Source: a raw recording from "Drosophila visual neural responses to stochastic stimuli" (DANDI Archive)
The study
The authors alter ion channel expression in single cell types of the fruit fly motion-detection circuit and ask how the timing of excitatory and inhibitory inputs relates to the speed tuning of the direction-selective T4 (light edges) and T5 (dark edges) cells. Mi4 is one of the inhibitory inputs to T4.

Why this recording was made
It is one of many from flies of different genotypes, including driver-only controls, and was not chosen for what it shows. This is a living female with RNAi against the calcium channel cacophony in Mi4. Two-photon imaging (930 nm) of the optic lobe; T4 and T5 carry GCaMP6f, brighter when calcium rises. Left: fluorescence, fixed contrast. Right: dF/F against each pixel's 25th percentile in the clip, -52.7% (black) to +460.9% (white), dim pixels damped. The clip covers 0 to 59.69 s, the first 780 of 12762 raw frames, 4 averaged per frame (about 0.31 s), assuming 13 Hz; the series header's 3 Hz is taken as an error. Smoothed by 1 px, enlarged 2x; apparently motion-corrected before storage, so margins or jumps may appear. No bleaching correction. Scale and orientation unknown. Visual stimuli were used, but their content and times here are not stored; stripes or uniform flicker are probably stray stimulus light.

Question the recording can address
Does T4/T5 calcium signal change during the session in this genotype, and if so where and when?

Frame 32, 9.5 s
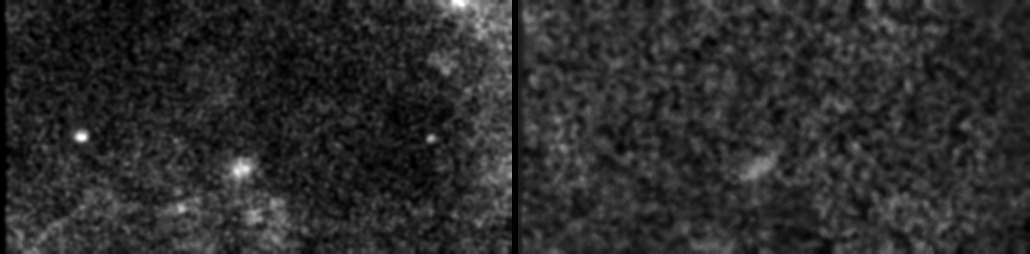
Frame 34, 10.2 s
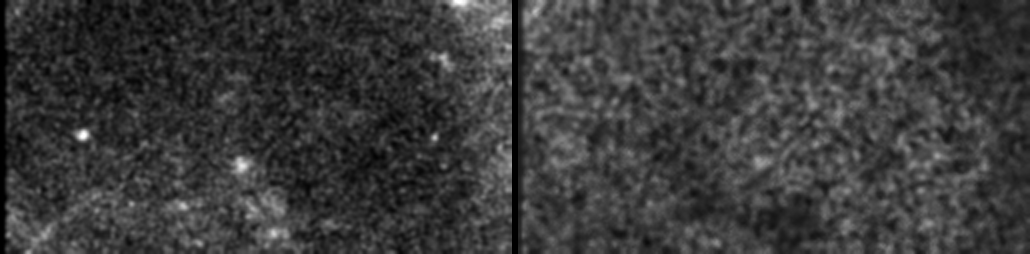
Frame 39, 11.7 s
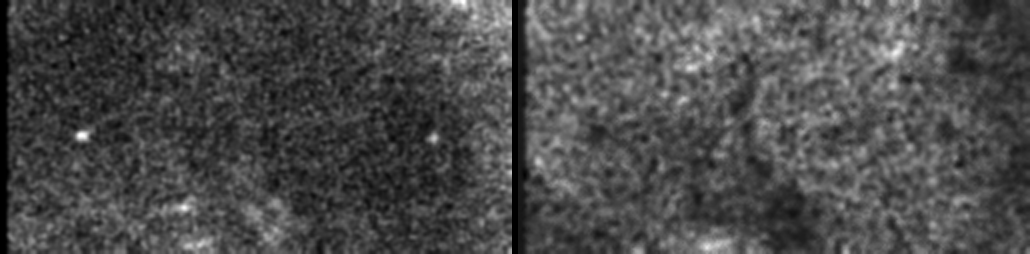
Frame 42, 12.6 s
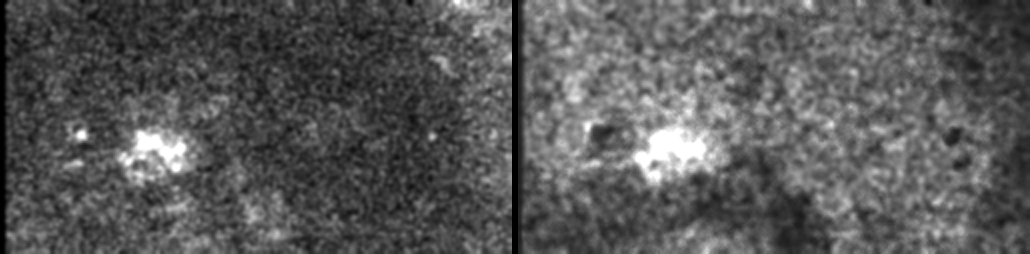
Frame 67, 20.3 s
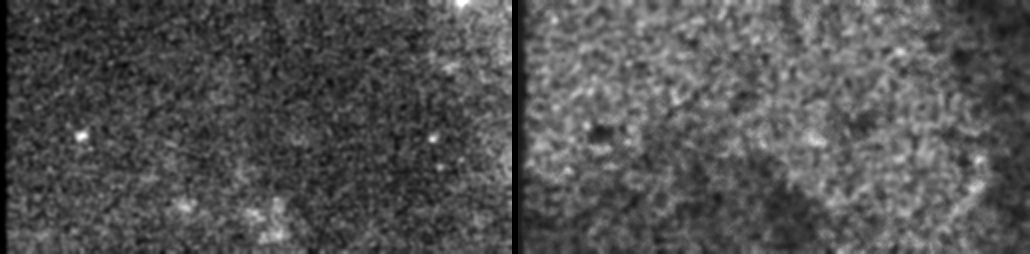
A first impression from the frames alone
Recruitment order of T4/T5 sites reverses between light cycles, and the stray-light time course changes with it. Seen: in the first cycle, activity leads toward the neuropil patches (11.7-12.6 s, mostly also 23.7-25.2 s). In the second it leads away from them (33.8-35.4 s and 46.2-47.7 s). Per the notes, whole-field light changes mostly early in each ramp of cycle one and late in cycle two. Inference: one edge crossing the display in opposite directions would give both effects, and stray light would act as an independent read-out of edge position. Noise or brain drift would not be expected to couple the two.

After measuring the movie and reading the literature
Fly motion-cell activity reverses with the stimulus edge
In this fly a band of calcium activity crosses visual neuropil one way in the first light cycle and the other way in the second, and the same reversal appears in 4 of 5 other flies, most likely because edges crossed the screen in opposite directions over a brain that maps visual space.

First, what could not be tested. There is no stimulus log, the clip holds two cycles, and the source paper could not be opened. The cause is therefore inferred.

T4 and T5 cells are laid out as a map of visual space, so an edge crossing the screen should light up their neuropil in order, and an edge going back should do so in reverse. In this fly a compact band of calcium moves down the image in cycle one, both as the background brightens (11.5-13.3 s) and as it darkens (23.5-25 s), and up in cycle two (33.5-35.5 and 46-47.7 s). Latency slopes are +9.2, +9.9, -10.9 and -8.9 ms per pixel. They barely move in six window choices, and nine windows without a ramp give nothing similar. Row latencies in the two cycles sum to a near constant, as the same path run backwards would.

The reversal is seen in 5 of 6 movies. Two others are firm in all ramps, including a Mi1-driver control. The slowpoke fly is firm for the brightening ramps and window-dependent for the darkening ones. The Mi4-driver control reverses along the other image axis, clearly in one band and less so in others. The sixth moves too much to test. So the reversal is not caused by the knock-down; whether the knock-down alters its size or delay was not examined.

Two parts of the first reader's account need narrowing. The stray light is indeed time-mirrored between cycles in this movie (4 of 4 cross-cycle pairs), but the full pattern appears in none of the other five, where calcium and motion contaminate the background. The coupling of the two effects therefore rests on one fly. And the patches are not the end point of the first sweep: the larger one peaks before it in cycle one and after it in cycle two, while the smaller one has no clean order.

Drift is a few pixels in the main movie, the band is local, and averaging over 0.31 s cannot create a 2 s sweep. Two earlier estimators did not recover the full pattern, one giving a wrong sign in one ramp, because patches and ramps entered the fit.

The likely cause is a sequence of light and dark edges sent in opposite directions. Which cells and neuropil carry the band, and whether the two directions use different T4/T5 subtypes, is untested. Retinotopic T4/T5 and full-screen edges in several directions are already in print (PMC8769539), and bleed-through of stimulus light is a recognised nuisance (PMC7515906). The observation is largely right and ordinary.

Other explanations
(1) Tissue drift or motion correction: about 1% for the main movie, whose two bright spots kept within a few display px while the sweep covers about 180. Motion is large in some other movies and was not separately corrected. 
(2) Stray light or striping alone: about 1%. The band is strong at columns 120-290 and faint or absent elsewhere. 
(3) Intrinsic waves: under 1%; sweeps share clock times across flies. 
(4) Effect of Mi4 cacophony RNAi: under 1% as the cause of the reversal; both driver-only controls show it. Whether the knock-down changes its strength or delay was not tested. 
(5) Different T4/T5 subtypes active for each direction: compatible with the main explanation, not separable here. 
(6) Opposed moving bars or another opposed-direction stimulus: about 4%. Bright plateaus of 8-9 s between rise and fall fit edges better.

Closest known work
Nearest: PMC8769539 (Henning et al. 2022), opened in passages. Same: GCaMP6f in T4/T5, full-screen ON and OFF edges in four or eight directions, retinotopically organised T4/T5 with mapped receptive-field centres. Differs: pseudo-random direction order, no Mi4 manipulation; the passages read show no latency sweep reversing and no stray-light read-out. What is left as new: at most the use of stray light as a stimulus clock, shown in one fly. 
PMC5047565, opened in passages: topographic T4/T5 terminal responses to gratings; no latency order. 
PMC13211874, opened in passages: ON/OFF edges and T4/T5 responses; no latency map seen. 
PMC7515906, opened in passages: stimulus-light bleed-through into detectors as a known nuisance; not used as a clock.

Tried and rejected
Measurements against my reading: peak-time maps over all bright blocks gave flat slopes in three main-movie ramps and a wrong-signed one in R2 (rho +0.42, p<0.001), since late patches and the brightness ramp entered the fit. Row means with one peak recovered F1 and R2 but not R1 and F2 in the main movie, and no reversal along rows in 15982339, which moves along columns. The stray-light mirror test failed in the other 5 movies. The smaller patch breaks the clean order. F1 and F2 of 15982677 are window-dependent. The final estimator and its windows were chosen after seeing the kymographs, so permutation p values are descriptive; ramp-free windows and six window choices are the check. A last search was refused.
Raw-data handling: four raw frames are averaged (0.31 s), much shorter than the 2 s sweeps; no projection over depth; dF/F was not used for the measurements. The excerpt is 780 of 12762 raw frames, so it cannot create the reversal but leaves only two cycles.

